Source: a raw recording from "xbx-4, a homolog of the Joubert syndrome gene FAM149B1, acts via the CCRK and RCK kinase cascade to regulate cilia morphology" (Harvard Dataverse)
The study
The authors examine XBX-4, the worm homolog of the Joubert syndrome protein FAM149B1, in sensory cilia. The collection holds GFP time-lapses of amphid, phasmid and AWA cilia in wild type and in mutants of dyf-18 (the worm CCRK kinase), made for kymographs and measurement of particle velocities. All deposited recordings are included, both those used for kymographs and those filed as not moving or discarded; which group this one belongs to is not stated.

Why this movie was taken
It is one of the wild-type AWA recordings. It shows the head of a live worm, imaged at the cilia of the AWA olfactory neuron. Grey is XBX-4::GFP from a gpa-4-derived AWA promoter (promoter and tag order inferred from the file name); dendrites and autofluorescence may also appear. Single plane, one channel, 250 frames 0.301 s apart (0 to 74.9 s), full field 512 x 512 px at 0.133 µm per pixel. No stimulus is recorded; age, immobilisation and body orientation are unknown. Light smoothing, fixed contrast with gamma 0.51, no bleach correction; the brightest spots may clip. The stack was probably motion-aligned, so shifting black edges or whole-image jumps can be artefacts.

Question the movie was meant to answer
Where is XBX-4::GFP in wild-type AWA cilia, and do any particles move along them, in which direction and how fast?

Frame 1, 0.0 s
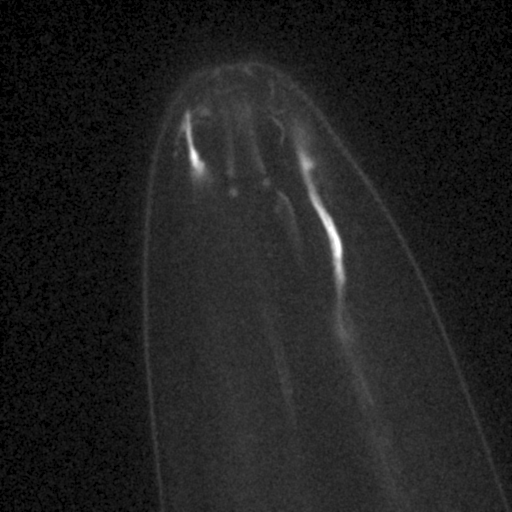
AWA is a pair of olfactory neurons in the worm's head. Each neuron sends a dendrite toward the nose, ending in a ciliary base and a branched, odour-sensing cilium embedded in the amphid sheath glia. In worm cilia generally, kinesin-2 motors carry intraflagellar transport (IFT) trains toward the tip and dynein-2 returns them. Mammalian FAM149B1 is linked to Joubert syndrome and to CCRK, a kinase that regulates ciliary length and IFT. The recording tests whether XBX-4 rides such traffic, diffuses, or stays anchored.

XBX-4::GFP is concentrated in the anterior endings of two processes, one on each side of the mouth, presumably the AWA pair. One process shows a thin, nose-directed shaft of about 7–9 µm that brightens into a swelling, probably the cilium and its base. The other carries a small knob at a similar distance from the nose, with hazy, defocused signal ahead of it. Behind it, a long bright stretch fades posteriorly. If the knob is the ciliary base, much XBX-4 lies in the distal dendrite, though focal depth and overexpression could contribute. The faint paired lines between them are probably the autofluorescent buccal lining. No discrete puncta stand out along either process, and one frame cannot reveal transport.

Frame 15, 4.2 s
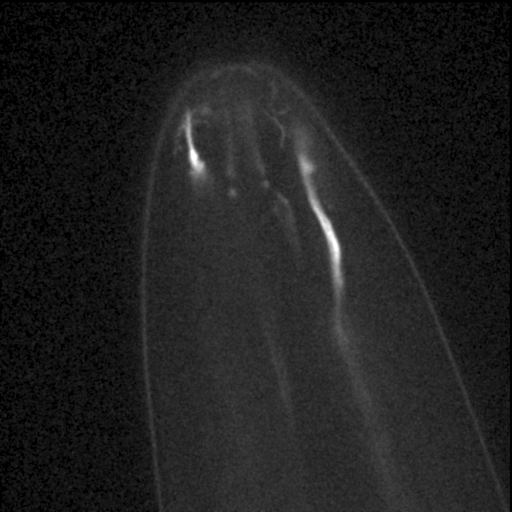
XBX-4 keeps the same distribution over these four seconds. In both presumed AWA endings, the thin shaft with its basal swelling and the knob with the long bright stretch behind it hold their shape, and no discrete particle can be followed along either one. In other worm cilia, IFT trains move at roughly 0.5–1.3 µm/s, so a train could have covered about 2–5 µm here, a large part of the shaft. A single bright burst of train-bound XBX-4 should therefore have been seen, but a continuous stream of trains could leave the average profile unchanged. Retention at the base and in the dendrite, a freely mixing soluble pool, and dim or closely spaced riders all remain possible.

The swelling at the base of the thin shaft looks more sharply knobbed by the end, while the knob shifts back by about 0.4 µm and the opposite dendrite and body outline shift sideways by about 0.1–0.25 µm. The shaft alone holds still to within about 0.1 µm, probably because the stack was aligned on it. A small movement or focus change of the head explains all this better than recruitment of XBX-4.

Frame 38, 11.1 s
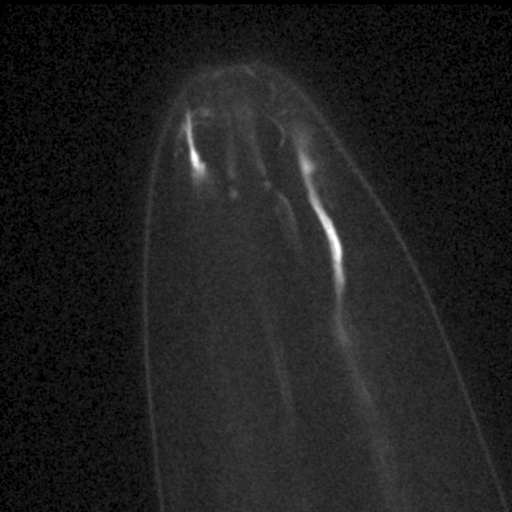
XBX-4 shows no net redistribution in either presumed AWA ending, while the head makes a small excursion and returns. Relative to the thin shaft, the knob slides back to about 0.7 µm behind its starting place near 6 s and most of the way forward again by about 10 s; the bright stretch about 10 µm behind it and the neighbouring fibres follow by smaller amounts. No spot leaves the knob or base, and none can be followed along a process, even though a train at typical worm IFT speeds would have covered about 3.5–9 µm, up to the whole shaft.

The basal swelling looks less sharply knobbed again as the tissue returns. This reversal supports the earlier view that the head moved or changed focus, rather than XBX-4 being recruited.

The steady dendritic profile does not prove anchoring. A soluble pool would look just as constant if the dendrite is thicker or better focused there and then leaves the focal plane. Bleaching and recovery would be needed to separate retention from balanced exchange.

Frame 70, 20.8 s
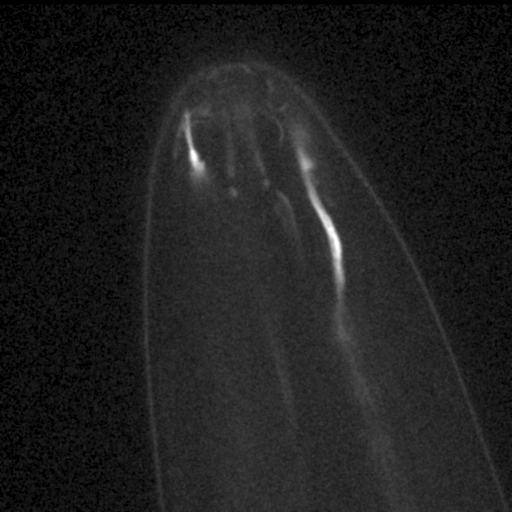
XBX-4 keeps its distribution for another ten seconds. The shaft and dendritic pool fade by only a few percent, about as much as the surrounding autofluorescent tissue, so bleaching is a better explanation than loss of protein. The knob and bright dendrite shift slightly with neighbouring structures, so the head moved rather than the protein.

A small bright grain stands out within the bright dendritic stretch, about 9 µm behind the knob. It lies at the same place along the dendrite in the earlier seconds too, so it is neither noise nor a moving carrier. It is probably a fixed accumulation of XBX-4 or a slight thickening of the dendrite, less than a tenth brighter than its surroundings.

The thin shaft also carries faint side processes near its front end, one angling backward beside it and another reaching toward the mouth. They persist throughout and are probably fine branches of the AWA cilium, which would place some XBX-4 beyond the main shaft, although a neighbouring process or autofluorescence remains possible. Stability over this time argues against a net surge of XBX-4, not against transport.

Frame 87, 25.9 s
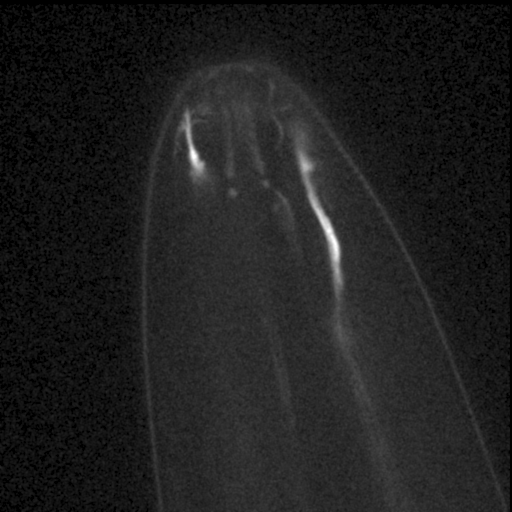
XBX-4 keeps its pools in both presumed AWA endings over these five seconds: the thin shaft with its basal swelling stays in place on one side, and the knob with the bright dendritic stretch stays on the other. No spot leaves either base or can be followed along a process. The grain within the dendritic stretch is harder to see in single frames but is still at its old place, about 9 µm behind the knob, which fits a fixed accumulation or thickening rather than a carrier.

The tissue itself moves slightly. The body outline, dendrite and neighbouring fibres shift sideways together by about 0.1–0.15 µm near 21.4 s and swing back by about 0.2–0.3 µm just before 25.9 s. The thin shaft seems not to move, probably because the stack was aligned on it, so these are shifts of the head relative to the shaft. A weak head bend or roll, probably from residual muscle activity, explains this best. It also changes focus: the faint dendrite behind the bright stretch looks narrower, which need not mean less XBX-4 there. Such bending would blur or tilt tracks in a kymograph unless the line followed the process.

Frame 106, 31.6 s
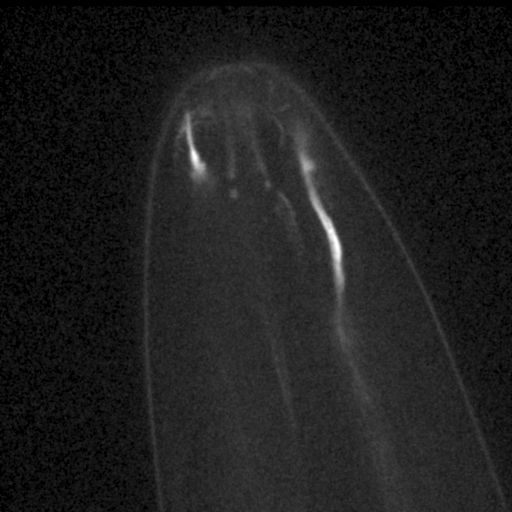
XBX-4 stays in the same pools in both presumed AWA endings over these six seconds, while the head makes another small excursion and returns. The thin shaft keeps its basal swelling, and the bright dendritic stretch stays behind the knob. No particle can be followed along either process, so there is still no visible net flow into or out of the cilium, although dim or closely spaced trains remain possible.

Between about 27 and 30 s the knob sits up to 0.3 µm farther back than at 25.9 s, and the dendrite and body outline lie about 0.15 µm farther to one side; by 31.6 s most of this has reversed. The buccal lining and neighbouring fibres move the same way, so residual head motion is again enough to explain the change. The dendrite behind the bright stretch looks patchier, most likely because parts of it tilt through the focal plane.

The knob persistently bulges to one side of its process, while hazy signal continues toward the nose. This could be an asymmetric ciliary base, since the periciliary compartment of worm cilia is a bulge of the dendrite (PMC3965213), or a short branch leaving the focal plane. Its identity as the base remains tentative without a transition-zone marker.

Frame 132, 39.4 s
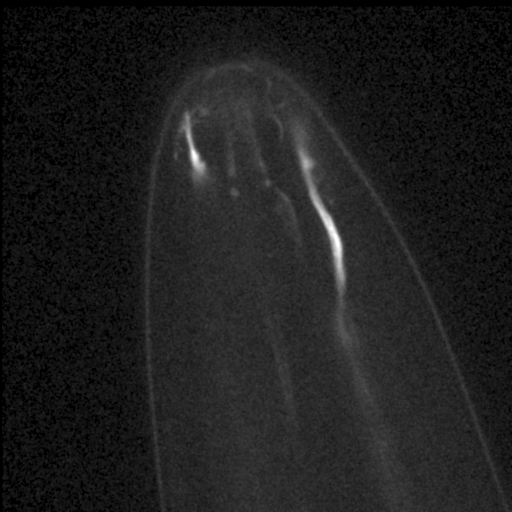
XBX-4 stays in its established pools through these eight seconds. The thin shaft keeps its basal swelling, the opposite knob keeps its sideways bulge, and the dendritic pool stays the same distance behind it. No bright spot can be followed into, out of, or along either process, so this stretch gives no speed or direction for XBX-4 transport.

One detail outside the main process becomes easier to pick out. A faint grain sits about 1.5–2 µm beside the dendrite, between the knob and the bright stretch. It is not new: weak signal lies at the same place beside the dendrite from the start. A train at typical worm IFT speeds would have moved several micrometres, so the grain is not a steadily moving carrier. It could be a fine AWA branch, autofluorescent material or a bit of a neighbouring process, seen better as focus changes. A faint arc beside the knob and the clearer outline of the nearby curved fibre fit such a focus change, as does the dendrite behind the bright stretch, which looks smoother again.

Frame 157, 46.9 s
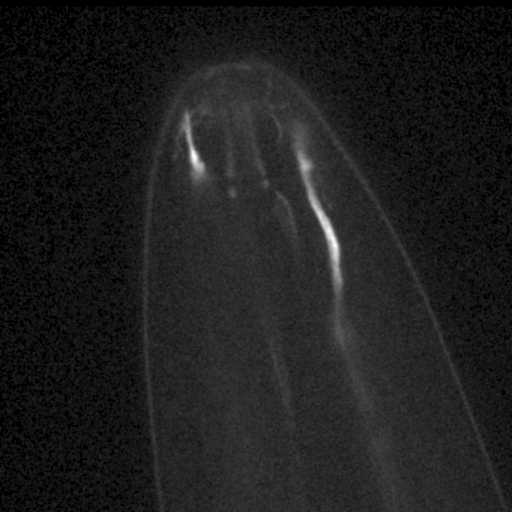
XBX-4 makes no visible net move in these seven and a half seconds. The thin shaft still ends in its basal swelling, and the knob and dendritic pool keep their spacing, with no spot travelling between them.

What moves is the head. The dendrite behind the knob, the nearby curved fibre and the body outline shift together by roughly 0.2–0.4 µm, mostly in the last two seconds. The thin shaft hardly moves, but the stack seems to have been aligned on it, so its stillness says nothing about the tissue. A small bend or roll, probably from residual muscle activity, again fits.

The grain beside the dendrite keeps its place relative to it throughout, losing only some sharpness toward the end, and never travels. The arc beside the knob and some fine detail near the nose fade too. That supports a stationary structure shifting in focus, not a carrier. The faint side processes of the thin shaft are also harder to see, so their fading should not be read as branches retracting or losing XBX-4.

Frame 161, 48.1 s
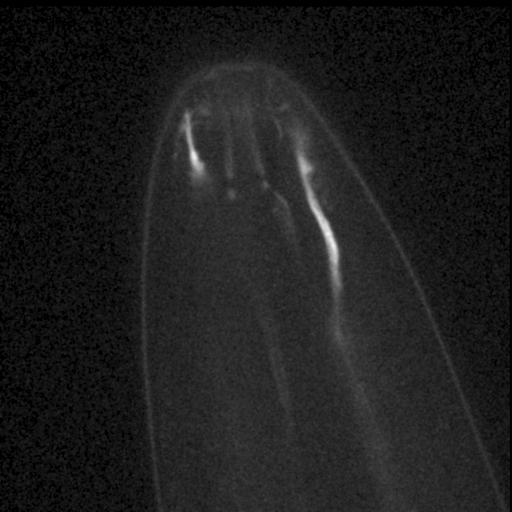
XBX-4 stays in the same pools, while a small head movement carries and refocuses the presumed AWA ending with the bright dendritic stretch. The knob and dendrite drift backward by about 0.3–0.4 µm, and the nearby curved fibre and body outline also shift. This fits weak residual muscle activity better than transport of XBX-4 toward the cell body.

The knob's sideways bulge becomes more sharply triangular, without a spot arriving or leaving. It is probably part of the ending's shape turning into focus, still either an asymmetric base or a short side branch. The thin shaft's faint side processes are easier to see again, supporting the view that their earlier fading was optical rather than branch loss.

The tiny grain within the dendritic stretch stands out again in the last two frames, at the same place along the dendrite where it was seen at 20.8 s. Its return after nearly half a minute marks a fixed accumulation of XBX-4 or a local thickening, not a carrier, so it gives no direction or speed.

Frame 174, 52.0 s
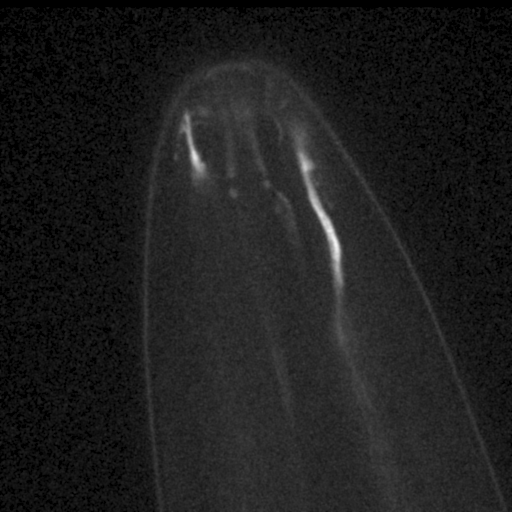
XBX-4 keeps its pools over these four seconds: the thin shaft still meets its basal swelling, and the knob and dendritic stretch keep their spacing. No particle can be followed along either process. The tiny grain within the dendritic stretch is less conspicuous than at 48.1 s, but it remains at the same place along the dendrite, so it is a fixed feature whose visibility varies with focus, not a carrier that left.

The separate grain beside the dendrite also stays at its old position relative to the knob, faint at first and clearer by the end. That strengthens the view that it is a stationary structure shifting in focus, although its identity is unknown.

The knob moves forward by about 0.4 µm, undoing its earlier backward drift, while the dendrite, curved fibre and body outline shift sideways together by about 0.2–0.3 µm. This reversal fits a small, residual head movement, not transport of XBX-4 within the neuron.

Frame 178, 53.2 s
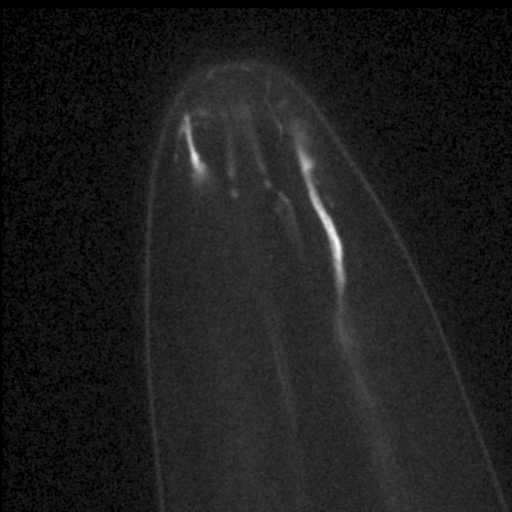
XBX-4 shows no net movement during this 1.2 s interval: the thin shaft and its swelling, the opposite knob, and the dendritic pool all keep their places in the neuron. A train at typical worm IFT speeds would cover only about 0.6–1.6 µm in this time, so the interval is a weak test of transport. Still, no spot can be followed along either process.

The dendrite, body outline and buccal lining shift sideways together by at most about 0.2 µm, and a fine thread running back from the nose ahead of the knob becomes sharper in the last frame. Residual head motion changing focus explains both better than sudden arrival of XBX-4.

The grain beside the dendrite holds its place, and a faint, broken line leads from it toward the knob. It is therefore probably part of a thin strand, perhaps a backward-angled AWA branch or a neighbouring process, rather than an isolated body.

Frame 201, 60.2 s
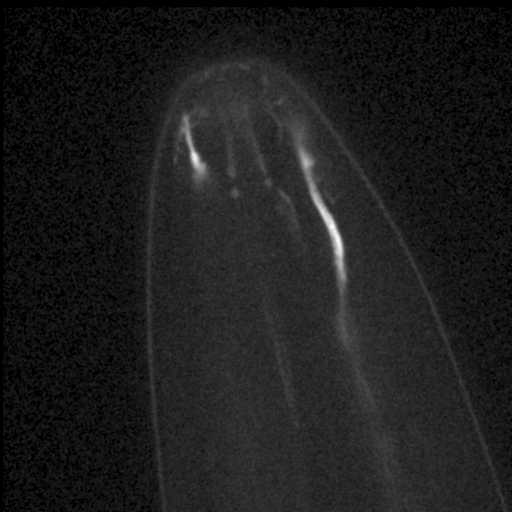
XBX-4 again makes no visible net move; the head does. The thin shaft and its swelling are unchanged. The knob slips forward by about 0.2 µm in the first two seconds, holds there for about five, and then starts a faster forward shift in the last half second, reaching about 0.45 µm in all. The dendritic stretch moves forward only about 0.1–0.2 µm but swings sideways by a similar amount with the body outline. Such unequal shifts fit a small tilt or bend of the head, not IFT, because the pools keep their shape and no spot separates from them.

The grain beside the dendrite now looks like the rear end of a short, oblique strand about 2 µm long, pointing forward toward the knob. It stays beside the same stretch of dendrite, supporting a fixed process rather than an isolated body. The strand could be a fine AWA branch curling backward, but it lies behind the presumed base and its join to the knob is not resolved, so a neighbouring process or autofluorescent fibre is equally possible.

The thread ahead of the knob blurs again, supporting a focus change rather than XBX-4 arriving there at 53.2 s.

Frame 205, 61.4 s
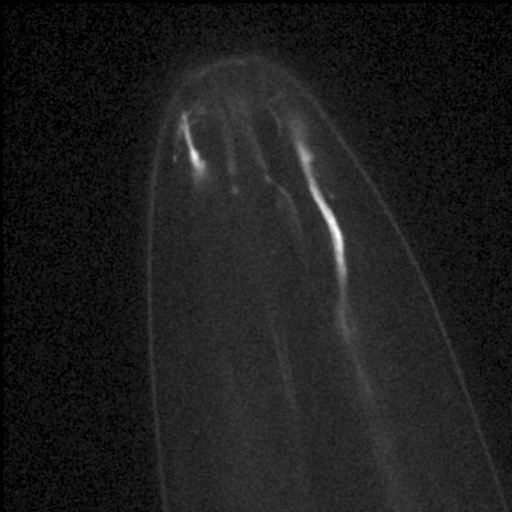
XBX-4 stays in its established pools through this 1.2 s: the thin shaft with its basal swelling, the opposite knob and the dendritic stretch are all unchanged. No spot can be followed along either process, though so short an interval tests transport only weakly.

The nose, knob, dendritic stretch and buccal lining all move forward by about 0.4–0.5 µm relative to the thin shaft, which keeps its place. The black border narrows by about the same amount. If the stack was aligned on the shaft, the simplest reading is that the shaft tilted or slipped back a little and realignment pushed everything else forward. The knob and dendrite move together to within about 0.1 µm and the pool keeps its shape, so nothing suggests XBX-4 flowing toward the cilium.

The structure beside the dendrite keeps its place but looks like a compact grain again, with its forward extension barely visible in single frames. A focus change explains this better than any change in the strand, and an AWA branch remains unconfirmed.

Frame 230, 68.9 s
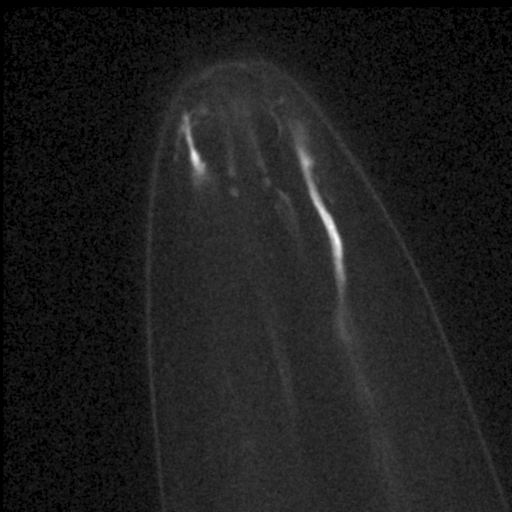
XBX-4 keeps its pools, and the head's movement reverses in steps. Over these seven seconds the thin shaft and its basal swelling hold their shape. The knob shifts backward by roughly 0.6 µm in all: part of it by about 65 s, a small forward slip near 66.5 s, and the rest at about 68.5 s. The dendrite goes back by about 0.3–0.4 µm and the buccal lining by about 0.3 µm. The black border widens over the interval, so realignment accounts for part of this. The reversal of the 61.4 s shift supports a small, reversible tilt of the head relative to the shaft rather than XBX-4 flowing toward the cell body.

The structure beside the dendrite again resolves into a short oblique strand around 62.6–67.7 s and stays at its place to the end, fainter in some frames than others. This favours a fixed, thin structure over an isolated grain, but its join to AWA remains unresolved.

The fine thread ahead of the knob sharpens into an arc as the body outline softens. This fits a change of focal depth, not XBX-4 delivery, and no carrier can be followed along either process.

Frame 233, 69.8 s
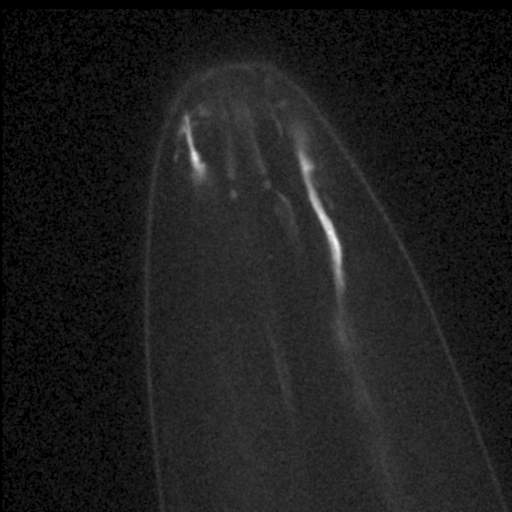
XBX-4 stays in the same pools, while the head continues the backward shift noted at 68.9 s. The knob and dendritic pool slide back together by about 0.4–0.5 µm in 0.9 s. That is near the lower end of typical worm IFT speeds, but the pool keeps its shape and spacing, and the tissue around it moves the same way. The buccal lining goes back by about 0.2 µm as the black border widens, so realignment accounts for part of this and slight tissue strain or tilt probably for the rest. A kymograph drawn on a fixed line could mistake this drift for retrograde transport.

The knob's sideways point sharpens again without a spot arriving, and the oblique strand beside the dendrite is still at its old place. Both fit fixed structures changing focus, as does the fading arc ahead of the knob. No carrier can be followed, though so short an interval tests transport weakly.

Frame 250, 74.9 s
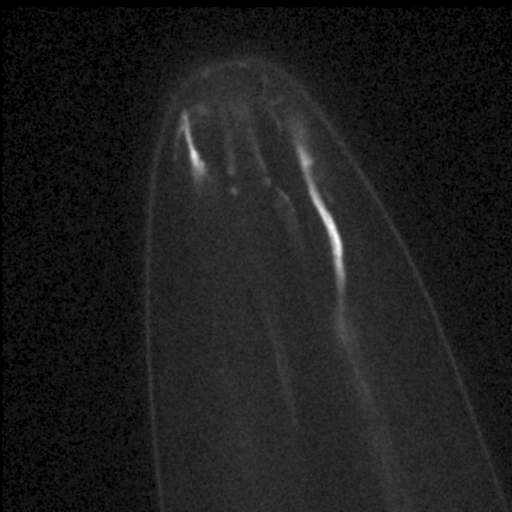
XBX-4 ends the recording in the pools where it began: the thin shaft with its basal swelling, the opposite knob, and the dendritic stretch behind that knob. The knob moves forward by about 0.6 µm over these five seconds and the buccal lining by about 0.3 µm. The black border narrows too, so realignment plus a small head rebound reverses the drift seen at 69.8 s. The dendrite moves forward less than the knob, which fits slight tissue stretch or tilt better than XBX-4 transport.

The faint backward-angled process beside the thin shaft converges with it about 2 µm behind its front end, strengthening the case for an AWA ciliary branch. The strand beside the opposite dendrite stays in place, as does the grain within the dendritic stretch.

Over 75 s, XBX-4 appears at the presumed cilia, their bases and the distal dendrite. The shaft and dendritic stretch dim by about a fifth, as does the surrounding tissue, so bleaching explains most of it. Following each process with head motion removed, no tilted track emerges. Regular carriers about a tenth brighter than the local signal, moving at 0.5–1.3 µm/s, should have shown; rarer, dimmer or closely spaced riders would not. Retention, balanced exchange and such hidden IFT all remain possible.

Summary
AWA neurons detect odours through branched cilia at the tips of their dendrites. In other worm cilia, kinesin-2 and dynein-2 carry IFT trains outward and back. Here XBX-4::GFP marks two presumed AWA endings. One has a shaft that measures about 8 µm with its basal swelling. The other has a knob, probably the ciliary base, and a bright dendritic stretch centred about 11 µm behind it.

These pools kept their shape from 0.0 to 74.9 s, and no carrier could be followed. The shaft and dendritic stretch dimmed by about a fifth, the same as the surrounding tissue, so bleaching explains most of the loss; an extra dip in the stretch at 48.1 s came with a head movement and partly recovered. The shaft held still because the stack was probably aligned on it. Relative to it, the knob swung back and returned three times (about 6, 28 and 49 s), jumped forward by up to about 1 µm near 61 s, moved back by 69.8 s and partly rebounded by 74.9 s. Residual muscle activity and realignment probably caused this. XBX-4 therefore shows a stable overall distribution, from retention, balanced exchange or unresolved transport.

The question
The movie answers partly. Location is fairly clear: XBX-4::GFP lies in the presumed ciliary shaft, basal swellings and distal dendrite throughout. No transition-zone or dendritic marker confirms these compartments, and promoter-driven expression may exaggerate the dendritic pool.

Movement was not found. With head motion removed, neither the shaft nor the opposite dendrite shows tracks in either direction between 0.3 and 2 µm/s, so there is no speed to give. Artificial carriers a tenth brighter than the local signal, one every six seconds at 0.5–1.3 µm/s, would have been detected. This does not show that XBX-4 is immobile: rarer, dimmer or closely spaced trains could be hidden, and early clipping of the brightest spots hides some detail. The grain noticed at 20.8 and 48.1 s is one fixed feature of the dendrite, about 9 µm behind the knob, present throughout. The 69.8 s drift carried neighbouring tissue with it.

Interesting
1. XBX-4 signal in the dendritic stretch is about twice that of the knob and similar to the opposite swelling, and a fixed grain sits within it. This could be a local reservoir, or simply a thicker or better-focused segment. The persistence is certain, enrichment is not. A z-stack with a cytosolic red marker, endogenous tagging and photobleaching recovery would separate these.

2. A faint process about 4 µm long meets the shaft roughly 2 µm behind its tip and angles backward; it is present from the start. AWA cilia normally branch repeatedly beyond a short unbranched segment (PMC3965213), so it is probably an AWA branch containing XBX-4, with moderate confidence. An AWA membrane marker and a z-stack would test its identity; comparing *dyf-18* mutants could then ask whether CCRK affects XBX-4 entry into branches.

3. A thin, beaded strand beside the other dendrite runs back about 4–5 µm from near the knob's bulge, at the same place all through the movie. It could be an AWA process curling back from the base, a neighbouring process or autofluorescence. Extra branches from the AWA ciliary base are known when IFT fails (PMC11593760), so one in a wild-type worm would be worth confirming. I am confident it is fixed, but not what it is. Imaging worms without the transgene would test for autofluorescence, and AWA and glial markers would identify its cell.

